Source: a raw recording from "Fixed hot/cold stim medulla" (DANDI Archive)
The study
The authors image live larval zebrafish by two-photon microscopy while the water flowing past them is warmed and cooled, to ask how neurons of the medulla (hindbrain) represent hot and cold.

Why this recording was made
It is one of many. Optical planes were recorded one after another, each during its own run of the same roughly 18 min temperature sequence. It was not chosen for what it shows and may be uneventful. The larva is 6 days post fertilisation, nac -/-, Elavl3-H2B:GCaMP6s. The calcium indicator is in neuronal nuclei: each small spot is a nucleus, brighter when its neuron is active. One grey panel; the plane is aimed at the medulla but may include neighbouring regions. There are 171 frames, each a 6.3 s average, covering 0-1068 s; faster changes are blurred. Pixels 0.893 µm. Approximate water temperature: 24.6 °C at first; 18.4 at 78 s; 25.0 at 105 s; 30.4 at 163 s; 28.5 at 195 s; 33.5 at 218 s; 31.9 at 322 s; 17.7 at 413 s, held to 497 s; 25 from 543 to 627 s; 32 from 663 to 735 s; 25.5 at 807 s; about 18 from 916 to 976 s; 29.1 at 1009 s; 25.1 at 1051 s; 29.5 at the end. Lightly smoothed, fixed contrast, no motion or bleaching correction; the focal plane can drift, and the picture may be rotated or mirrored.
Question: does the fluorescence of nuclei in this plane change as the water warms and cools, and if so which nuclei, where and when?

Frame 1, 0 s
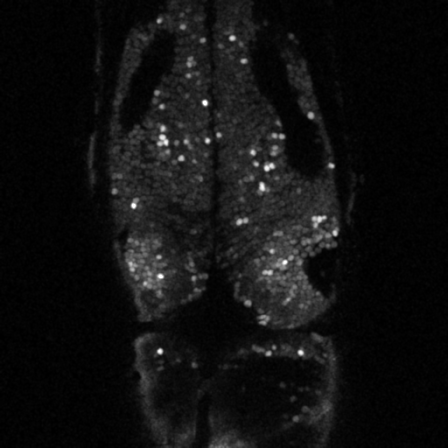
The medulla of this 6-day-old larva lies on both sides of the dark midline, its two halves packed with neuronal nuclei. The flanking dark areas, poor in nuclei, are probably neuropil, where axons and dendrites meet. Beyond it, two dense clusters of brighter nuclei are probably cerebellum, most likely largely granule cells, and across the gap the nucleus-poor territory with a thin rim of cells is probably midbrain tectum, which would put the head toward that end.

In larval zebrafish, trigeminal and other somatosensory neurons detect skin temperature and feed hindbrain circuits that adjust swimming, so the fish can avoid harmful heat or cold. The experiment cools and warms the water to ask which medullary neurons follow heat, cold or the direction of change. Spikes admit calcium, which reaches the nucleus and brightens H2B:GCaMP6s; the signal decays over seconds, so it reports sustained activity better than single spikes.

The water is now near 24.6 °C, before the first cooling. Most medullary nuclei are dim, while scattered cells and small groups on both sides are bright, as are many cerebellar cells. These may be spontaneously active, or simply rich in indicator; one frame cannot separate the two, and none can yet be called thermosensitive.

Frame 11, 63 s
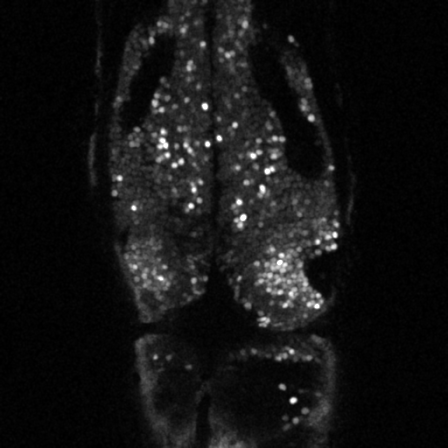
Neurons across the medulla are becoming more active as the water cools toward its first minimum, 18.4 °C at 78 s. Little changes up to 31 s. At 44 s many formerly dim nuclei brighten together on both sides of the midline, including cells bordering the neuropil and a few in the lateral strips outside it; some fade by 50 s, and by 63 s a wider set is lit, reaching the end of the medulla farthest from the cerebellum. Within this fluctuation, a few cells beside the midline near the cerebellum rise from about 44-50 s and hold, which suggests steadier drive. Some other cells stay bright throughout, so they are either tonically active or rich in indicator.

The presumed cerebellum responds on both sides, but unequally: many cells brighten on the notch side from 38 s and strengthen to 63 s, whereas the other side gains briefly at 38-50 s and falls back. A few tectal cells on the notch side also brighten. A slight tissue shift may contribute at the cerebellar edge, but does not explain the widespread rise.

Cold or cooling input could drive this, but the brief common brightening at 44 s would also suit a swim or arousal; one cooling cannot tell.

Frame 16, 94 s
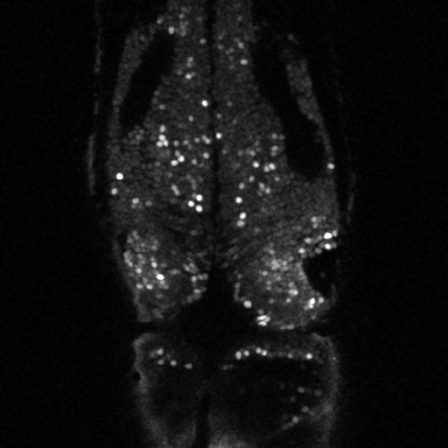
Much of the medulla's active population peaks at 69-75 s, just before or around the cold minimum, then quiets as the water rewarms. Cells of the lateral strips flare with it at 69 s, so the peak is broad rather than confined to one cell class. The part farthest from the cerebellum fades first, largely dim by 82-88 s. Because nuclear calcium clears over seconds, firing probably dropped earlier than the fluorescence, so some cells may follow cooling itself, or adapt, rather than report steady cold.

Both cerebellar sides rise together at 69-82 s, the notch side more strongly, and then fall by 94 s. Cells inside the tectum on the notch side also dim.

Small medullary groups flanking the midline near the cerebellum keep their signal longest. Opposite the notch, two cells of a trio are bright from 69 s, while the third climbs steadily from before the minimum to 94 s, so it is a slow recruit to the cold rather than a warming cell. Across the midline a matching group is bright by 69 s and only begins to fade by 94 s. Some tectal rim cells gain late. A swim bout or arousal remains possible; later coolings must repeat the pattern.

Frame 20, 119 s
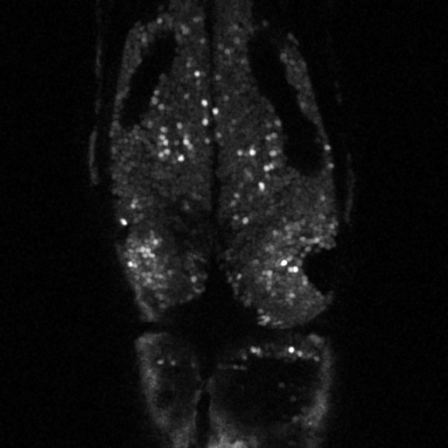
Rewarming is accompanied by both falling activity and a slow change of depth, so the two must be separated with care. Cerebellar activity on the notch side, already declining from 82 s, keeps falling smoothly to 113-119 s, as expected if its cold-related drive is fading. The opposite side dims by 107 s and brightens again by 119 s. Meanwhile the cerebellar notch widens steadily from 88 to 107 s and the dim background nuclei and tectal midline change gradually. Tissue expanding or relaxing as the water warms would do that better than a single swim.

The medullary trio beside the midline and its partners across it lose most of their signal at 101-107 s, with the water near 25 °C, and the interior tectal cells fade. Loss of cold drive would explain this, since the trio had risen during cooling, but leaving focus probably exaggerates how abrupt it looks.

Cerebellar cells near the lateral notch remain in similar focus from 107 to 113 s; five are bright there, and some dim by 119 s. A medullary cell near the midline stays bright, while others beside it appear by 119 s. These could be active, or newly in focus.

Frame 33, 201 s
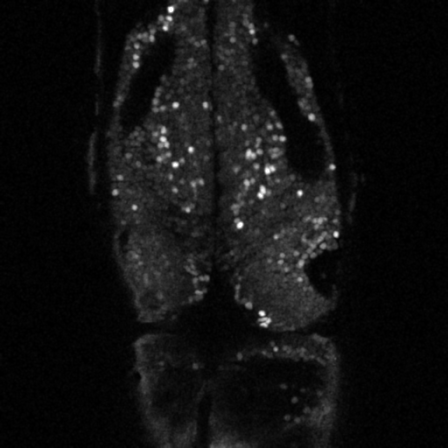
Neurons at the medulla's lateral margin, outside the neuropil on both sides, become active as the water warms. The strips are dim from 88 to 144 s, flare at 151 s together with the cells bordering the neuropil and the far end of the medulla, fade at 157 s, then build from 163 s at 30.4 °C and hold many bright nuclei at 170-195 s. The far end flares again near 170 s. These outlying flares last one or two frames, and some of the same strip cells also flared at 44 and 69 s while the water cooled, so those cells share a fluctuating drive such as arousal or swimming. Other strip cells stayed dim then and light only now; they are the better warm-driven candidates. Clustered medullary cells on both sides stay bright throughout and so do not follow temperature closely.

The cerebellum runs the other way: cells on both sides wake again at 119-132 s, while the water slips from 25.0 to 23.7 °C, and quiet by 151 s as warming begins. Even this small cooling may drive them. A small group on the side opposite the notch flares at 182-188 s.

At 201 s the cerebellar and tectal outlines shift, so newly visible cells near the midline and inside the tectum may simply have entered focus.

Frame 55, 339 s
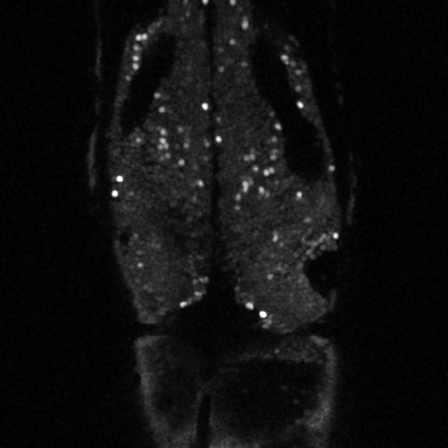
Medullary neurons are widely active through the fast step to heat (28.5 °C at 195 s, 33.5 °C at 218 s), and then flicker rather than adapt smoothly. From 195 to 226 s many nuclei are bright on both sides of the midline, with a chain running toward the cerebellum and a cluster at the cerebellar notch. By 245 s most of the chain is dim, yet at 251 s it is as widely lit as at 226 s, and brief returns follow near 270, 283, 302 and 320 s. Much of this chain had also flared during the first cooling, so heat cannot be its only drive. Fluctuating arousal or motor activity during the heat is more likely than steady adaptation, although small focal shifts may add to the flicker.

Other neurons persist. Cells in the lateral strips stay bright. Two at the medulla's lateral edge, on the side opposite the notch, strengthen by 245-270 s and remain bright through 339 s; one of them was also bright around the first cold minimum, which argues against heat specificity.

Cells along the cerebellum's medial borders brighten from about 190-200 s, are strongest at 245-270 s and mostly fade by 314 s, while the cerebellar interior stays quiet. The border cells therefore differ from the cells recruited by cooling.

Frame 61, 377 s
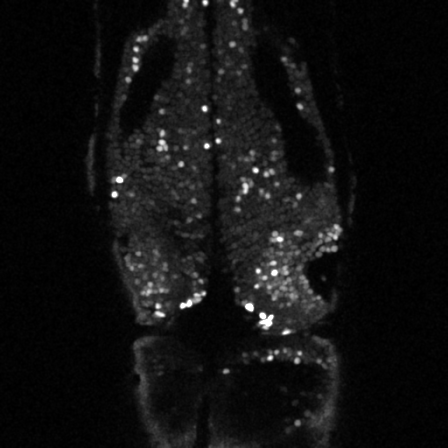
The cerebellum is becoming strongly active as the water cools from 31.9 °C at 322 s toward 17.7 °C at 413 s. Cells along its medial borders gain from 346 s, a few inside the notch side follow at 352-358 s, and by 371-377 s dozens are bright there, with fewer on the other side. Tectal rim cells on the stronger side join from 358 s. The unequal cerebellar rise with tectal partners resembles the first cooling, which strengthens a cooling-related reading, although arousal or motor activity remains possible. Slow focal drift may add some border cells, but not this progressive recruitment among steady neighbours.

The medulla changes less. One cell beside the midline switches on by 352 s and stays bright, and several at the far end gain by 371-377 s, while cells along the notch-side neuropil border fade. The lateral-edge pair proposed as heat-sustained is still bright, which weakens that idea, though the coldest water is yet to come.

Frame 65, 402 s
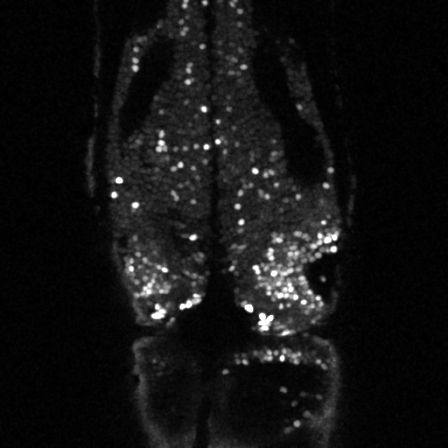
The cerebellum is recruiting more neurons on both sides as the water nears its cold hold (17.7 °C at 413 s). On the notch side, activity spreads and strengthens, with a band of bright cells along the notch by 396 s. The opposite side follows with fewer cells, rising clearly by 402 s. Tectal rim cells on the notch side brighten in parallel. This repeats the first cooling, including its stronger notch-side response. Shared cold or cooling input, perhaps through mossy fibres to granule cells, could produce it; arousal or swimming could too.

The medulla exchanges active cells. On the notch side, two neurons beside the midline near the cerebellum switch on at 396-402 s, with the water near 20 °C, at the same place as the group that lit around the first cold minimum. A transverse row reaching the midline appears by 383 s, and more cells light near the midline at the far end by 402 s. Meanwhile the lateral strips lose bright cells, most clearly on the notch side, supporting warm drive there. The lateral-edge pair stays bright well into the cold, so it is not heat-specific. Outlines shift little, making focus an unlikely main cause.

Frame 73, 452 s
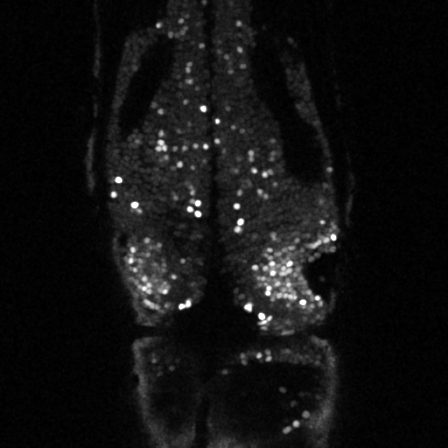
The cerebellum's response passes its peak and weakens although the water stays cold (17.7 °C from 413 s), so part of it follows cooling or adapts; many cells are still active at 452 s, so a sustained cold signal is not excluded. Notch-side activity is strongest at about 408-421 s, then declines through 452 s, and the tectal rim cells fade with it. On the other side, medial cerebellar cells flare at 421-433 s and are mostly dim by 446 s. A slight focal shift near the end may exaggerate some losses at the borders, but the dimming is gradual and the transverse medullary row stays in place.

A few medullary neurons do the opposite. The trio beside the midline, near the cerebellum on the side opposite the notch, switches on between 408 and 427 s and stays bright, its last cell joining latest, as it did in the first cooling. Across the midline, two partners already lit by 402 s hold their signal, and a third gains by 427-439 s before easing. The return of both groups at the same places makes them candidates for cold signalling; rewarming will test this.

The last bright cells in the opposite lateral strip dim steadily, further supporting warm drive there.

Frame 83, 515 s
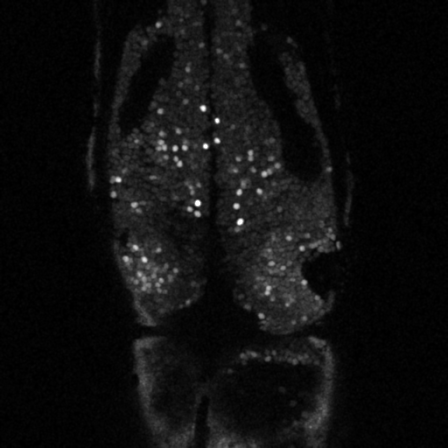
Much of the cerebellum's activity lasts through the cold hold and drops only as rewarming begins after 497 s. On the notch side, dozens of cells remain active at 465-503 s, although individual cells trade places in brightness, and most dim steeply by 515 s; the tectal rim cells follow the same course. The opposite side dims less. So besides a cooling peak that adapts there is a sustained cold-associated component, perhaps ongoing granule-cell drive or continued motor activity. Cells along the cerebellum's medial borders behave differently, fading during the cold itself.

In the medulla, the trio beside the midline near the cerebellum holds its signal to 503 s; by 515 s two of the three have dimmed and one remains bright. Across the midline, one cell declines slowly during the hold, while its neighbours stay bright and one is little changed at 515 s. This supports sustained cold signalling for most of them. However, the notch outline changes and the lateral-edge pair also dims at 515 s, so a focal shift may exaggerate the fall.

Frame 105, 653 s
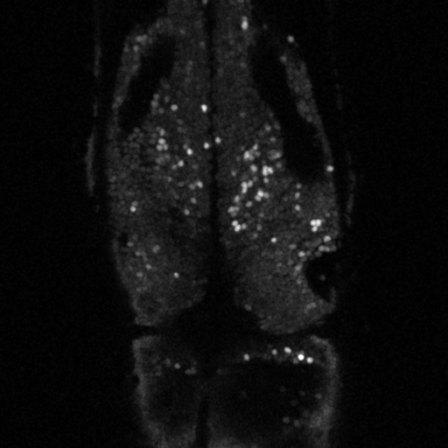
Medullary neurons are responding again to heating, but only once the water passes about 26-28 °C. The rewarming from cold to 25 °C (497-543 s) leaves the medulla quiet, and it stays so through the 25 °C hold. Activity then builds from 641 s, and by 653 s dozens of cells are bright on the notch side, in a chain running from the neuropil border toward the midline and cerebellum, with a cluster by the notch. The opposite side gains fewer. This repeats the 226 s pattern and favours entry into heat over warming in general, although arousal remains possible and a slight focal shift may add some cells.

The cold-associated trio and its partners are off by about 528-534 s and stay off through 628 s, while cells at the midline end of the transverse row outlast them; this strengthens a sustained cold reading. Cerebellar activity has fallen on the notch side by 515-528 s and on the opposite side by about 559 s, with a modest return there at 609 s.

Lateral-strip cells brighten from about 572 s, before heating, so they may respond to relief from cold as well as to heat. Several tectal rim cells strengthen while the cerebellum stays comparatively quiet, so the two are not tightly coupled.

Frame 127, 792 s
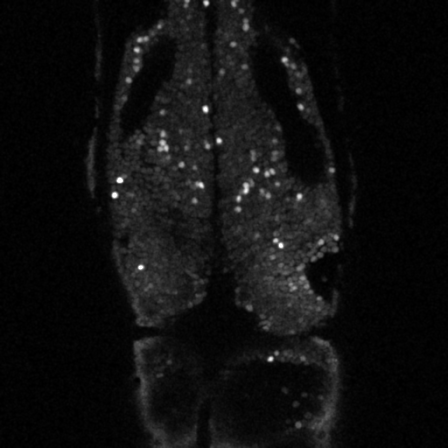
Medullary neurons keep firing through the hold at 32 °C (663-735 s). Much of the notch-side chain and the cells bordering the neuropil on both sides stay active from 653 to 772 s, although the chain dims briefly at 666 s. It thins by 792 s, losing its cerebellar end, which fits falling heat drive. This is steadier than the flickering activity of the first heat, so the chain need not adapt to warmth; its drive probably varies with the animal's state as well. A focal change near 792 s may exaggerate the loss, since two midline cells from 653 s reappear.

The lateral strips light on both sides by 678 s and stay active through 792 s, so warm drive there is repeated, with a slow decline or lingering activity.

Notch-side cerebellar cells begin brightening by 766-792 s, as in earlier coolings, although only modestly. A compact group on the other side flares at 666 s and again at 685 s, while the rest of the cerebellum stays quiet, so not all cerebellar activity follows cooling. The lateral-edge pair returns at 766 s after absence in the heat, so it is neither reliably tonic nor heat-specific.

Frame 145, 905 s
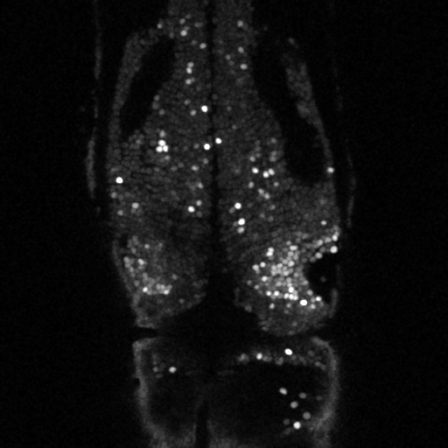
Cooling again recruits the cerebellum, now for the third time, as the water falls toward about 18 °C (reached near 916 s). Notch-side cells rise at 798-817 s at the end of the first cooling ramp, weaken through 848 s while the water only drifts from 25.5 to 24.4 °C, then build from about 860 s as fast cooling resumes, to their strongest at 905 s; the opposite side follows more weakly. The two phases match the uneven cooling, so the rate of cooling probably contributes as well as the temperature, though separate motor or arousal episodes are possible. Interior tectal cells on the notch side brighten with the second rise, while tectal rim cells are already active by 829-848 s.

Medullary populations exchange roles. The warm-associated lateral strips lose their bright cells by 867 s, and the notch-side chain fades by 829-848 s. Beside the midline toward the cerebellum, the notch-side pair seen in the previous cold hold switches on at 885-892 s, near 22 °C, and a first trio cell opposite follows at 905 s; others gain at the far end. Steady outlines and a persistently bright medullary cluster argue against focus as the main cause. Whether these midline cells keep firing in steady cold depends on the coming hold.

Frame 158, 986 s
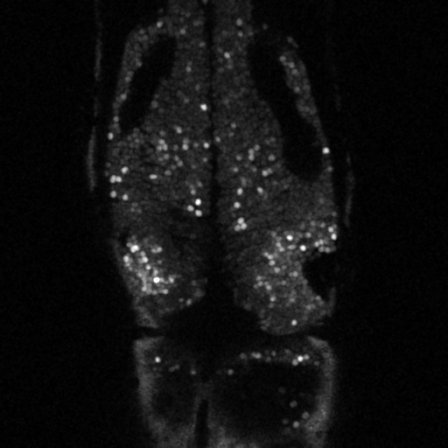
Two small groups of medullary neurons beside the midline, near the cerebellum, signal sustained cold. Opposite the notch, the trio assembles in sequence: one cell is bright and another faint at 905 s, the third joins by 930 s, and all three stay bright to 980 s. Across the midline, two partners bright since about 892 s hold and a third strengthens by 923 s. Both groups are dimming by 986 s, about 10 s into rewarming, but are still plainly visible. The same positions lit in both previous coolings, so cold input is the best explanation, though sustained arousal is possible.

The cerebellum adapts only in part. Notch-side activity is strongest at 911-923 s and falls to roughly 60% of that by 974 s while the water stays cold, with dozens of cells still lit; interior tectal cells fade late. The opposite side peaks at 917 s and again near 949 s, so its decline is uneven. Far-end medullary cells quiet late in the hold.

At 986 s the lateral strips and the opposite cerebellar side brighten, possibly from warming, but the notch outline changes and extra lateral-edge cells appear, so a focal shift contributes and probably exaggerates the midline cells' fall.

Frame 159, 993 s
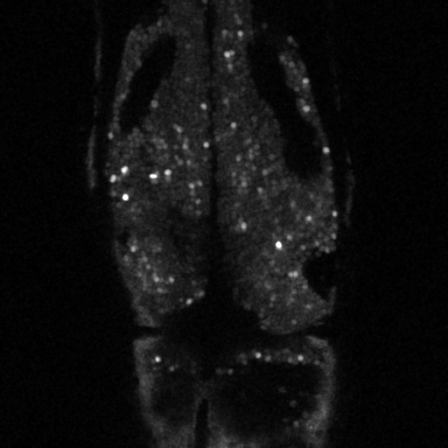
The brain has probably shifted through the optical plane as the water rewarms steeply (about 18 °C at 976 s, 29.1 °C at 1009 s), so most of this turnover is not a clean thermal response. Within one 6 s frame the midline trio falls almost to background, the partner group across the midline shrinks to one moderate cell, and both cerebellar sides lose most of their bright cells. Nuclear calcium usually clears more slowly, and neighbouring dim nuclei and the tissue texture change too. Falling cold drive probably contributes, but this frame cannot time it.

Two notch-side lateral-strip neurons brighten, as in earlier warmings, but the opposite strip dims, so support for warm drive is partial. New bright cells near the notch, at the far end beside the midline and in the opposite medulla could be warming-driven or newly in focus. Tectal rim cells mostly persist while interior ones fade.

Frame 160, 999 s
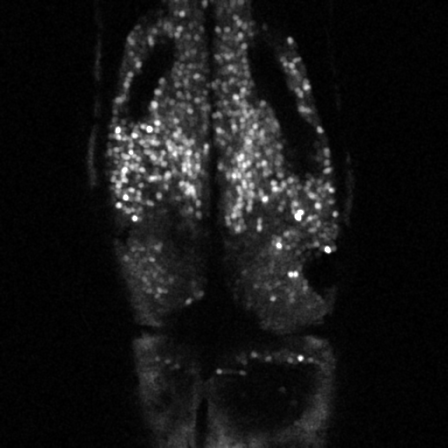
Medullary neurons are recruited en masse during steep rewarming, in the broadest activation of the recording. Within one 6 s frame, some two hundred nuclei are bright in the medulla, about four times as many as in the frame before, most densely in the part nearer the cerebellum: beside the neuropil opposite the notch and in long columns flanking the midline. The far end joins less strongly. Both lateral strips light too, but as part of a burst so general that it says little about warm drive there.

The rise is real activity rather than focus, because the notch and midline barely move; a streaked tectal cell suggests only slight motion within the frame. Nor is it brain-wide: the cerebellum stays dim, and the tectal rim gains little. A hindbrain motor or arousal event would have this distribution; in other larvae, hindbrain neurons over several segments fire in step with swim bouts [PMC6134141].

By interpolation the water is only about 26 °C, cooler than earlier heat holds with weaker responses, so absolute heat is a poor explanation. Rapid warming alone is doubtful too: other recordings made under much the same rewarming, in this larva and another, show no such burst. A vigorous swim or struggle, perhaps prompted by the warming, is more likely, but behaviour was not recorded.

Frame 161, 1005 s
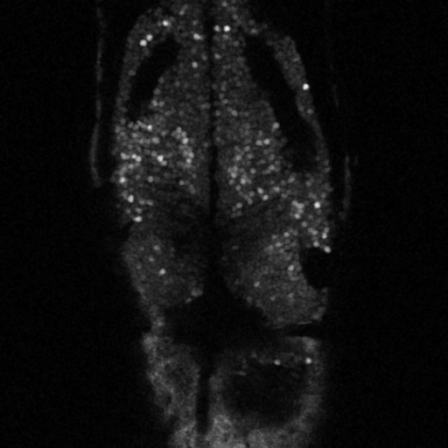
The larva probably moved during this steep rewarming, carrying a different depth of brain into the plane, so the shrinking of the medullary burst is not simply neurons falling silent. About half of the bright medullary nuclei are lost within one 6 s frame and the rest are dimmer. Nuclear calcium clearing over seconds could account for part of this, but the notch, the opposite cerebellum and the tectal outlines all change shape. A few nuclei are drawn into short streaks, which suggests motion within the frame average.

Medullary neurons are still active in the regions that lit at 999 s: beside the neuropil opposite the notch, in shortened groups flanking the midline, and near the notch. The burst therefore outlasts a single frame, though with the depth altered these need not be the same cells. Because the displacement comes just after the burst, a vigorous swim or struggle is a natural common cause, with warming as its possible trigger; neither is recorded.

The lateral strips dim except for single cells, against expectation for warm drive, but focus may explain it. The cerebellum stays mostly quiet.

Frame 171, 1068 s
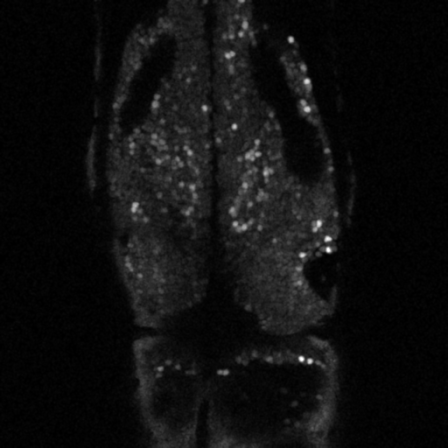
Medullary neurons are recruited again during the final rewarming, from 25.1 °C at 1051 s to 29.5 °C. In the last frame, 1068 s, notch-side cells form the familiar chain toward the midline and cerebellum, with a fainter column opposite, and the notch-side lateral strip and far-end midline cells light. The opposite strip barely responds. The return of the chain on entry into warmth, as at 226 and 653 s, favours heat drive, but it appears in one frame, the tissue texture changes with it, and the same cells have also flared in brief bursts during cooling. A swim or arousal therefore cannot be excluded.

Before that, the medulla was sparse. By 1018 s the tectum regained its usual outline, so the brain had returned to roughly its earlier depth, and most of the burst was gone. Clusters on both sides persisted to 1055 s as the water cooled, whereas two midline cells faded by 1037 s.

Cerebellar cells on both sides were only modestly active from 1018 to 1055 s and did not build up as the water cooled from 29.2 to 25.1 °C, so cooling within the warm range does not recruit them; they were quieter still by 1068 s, except near the notch. Tectal rim cells flared at 1018-1024 s, so they did not simply follow temperature.

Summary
In larval zebrafish, skin thermosensory neurons feed hindbrain circuits. Here, nuclear calcium suggests that different neuronal populations take turns as the water changes. At 24.6 °C (0 s), scattered medullary and many cerebellar cells were already bright. Cooling below about 26 °C raised cerebellar activity, more on the notch side (38-82, 371-421, 798-817 and 867-923 s). It partly adapted in the cold, with dozens of cells still active late in both holds, and its interior was low in the heat.

Small medullary groups flanking the midline near the cerebellum came on in all three coolings (about 50-101, 402-521 and 892-986 s) and were off in the following warmth. Warmth held the lateral strips active (163-400 and 572-830 s). The notch-side chain lit on entry into heat (195-226, 641-772 and 1068 s), but also flared briefly with much of the medulla during cooling (44 and 69 s), so it is not a pure heat signal. The broadest activation, at 999 s, was confined mainly to the medulla, preceded a displacement of the brain, and did not occur in comparable recordings; it was probably a motor or arousal event. Some clusters stayed bright across temperatures. Focal shifts, partly tied to temperature and strongest at 1005 s, limit timing.

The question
Yes, for a minority of nuclei. About one in six of the separable nuclei (some 60 of 385) were brighter in both long cold holds than in the heat and in the intervening 25 °C periods, several times more than chance alignment gives. They lie mostly in the cerebellum, beside the medullary midline near the cerebellum, at scattered places along the medulla, and among the tectal cells on the notch side. Other planes of this larva and another larva show the same kind of cold-on population.

Heat-on nuclei are fewer and do not exceed chance over the whole plane; they do in the lateral strips, where about 10 of 18 were brighter in both heat holds than in the cold. Some other strip cells also flared during the first cooling, so the strips are mixed.

Thermal drive is therefore likely for the cold groups and for part of the strips. Unrecorded swimming and uncorrected depth changes prevent firm assignment of single cells, and of the chain.

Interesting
1. Cerebellar cells were active at 24.6 °C at the start, but mostly quiet at a steady 25 °C after the long cold hold (559-627 s). Their activity may depend on thermal history or the rate of cooling, not on temperature alone; the lull at 829-848 s, when cooling nearly stopped, fits this. Moderate to low confidence, because arousal at the start of the run and drift could contribute. Test: matched steps to 25 °C from cold and from heat, at several rates, with a granule-cell marker and tail recording.

2. The midline cold groups recur at the same positions in three coolings, with a similar order: the notch-side pair comes on with or before the trio opposite, and the same trio cell comes last. They could be a small bilateral cell set with graded cold thresholds, perhaps for swim control. Fairly confident of the recurrence, less of the order, and not of the function. Test: slow staircases of cooling with registered volumetric imaging, then ablation or photostimulation of these cells while measuring cold-evoked swimming.

3. Lateral-strip cells brightened from about 572 s at 25 °C, before heating, although nearly the same temperature at 0 s found them mostly dim. Their response may depend on recent cold, through sensory adaptation or rebound from inhibition. Low to moderate confidence, since drift or arousal could contribute. Test: approach 25 °C from cold and from heat at matched rates, with and without blocked inhibition, and with drift correction.

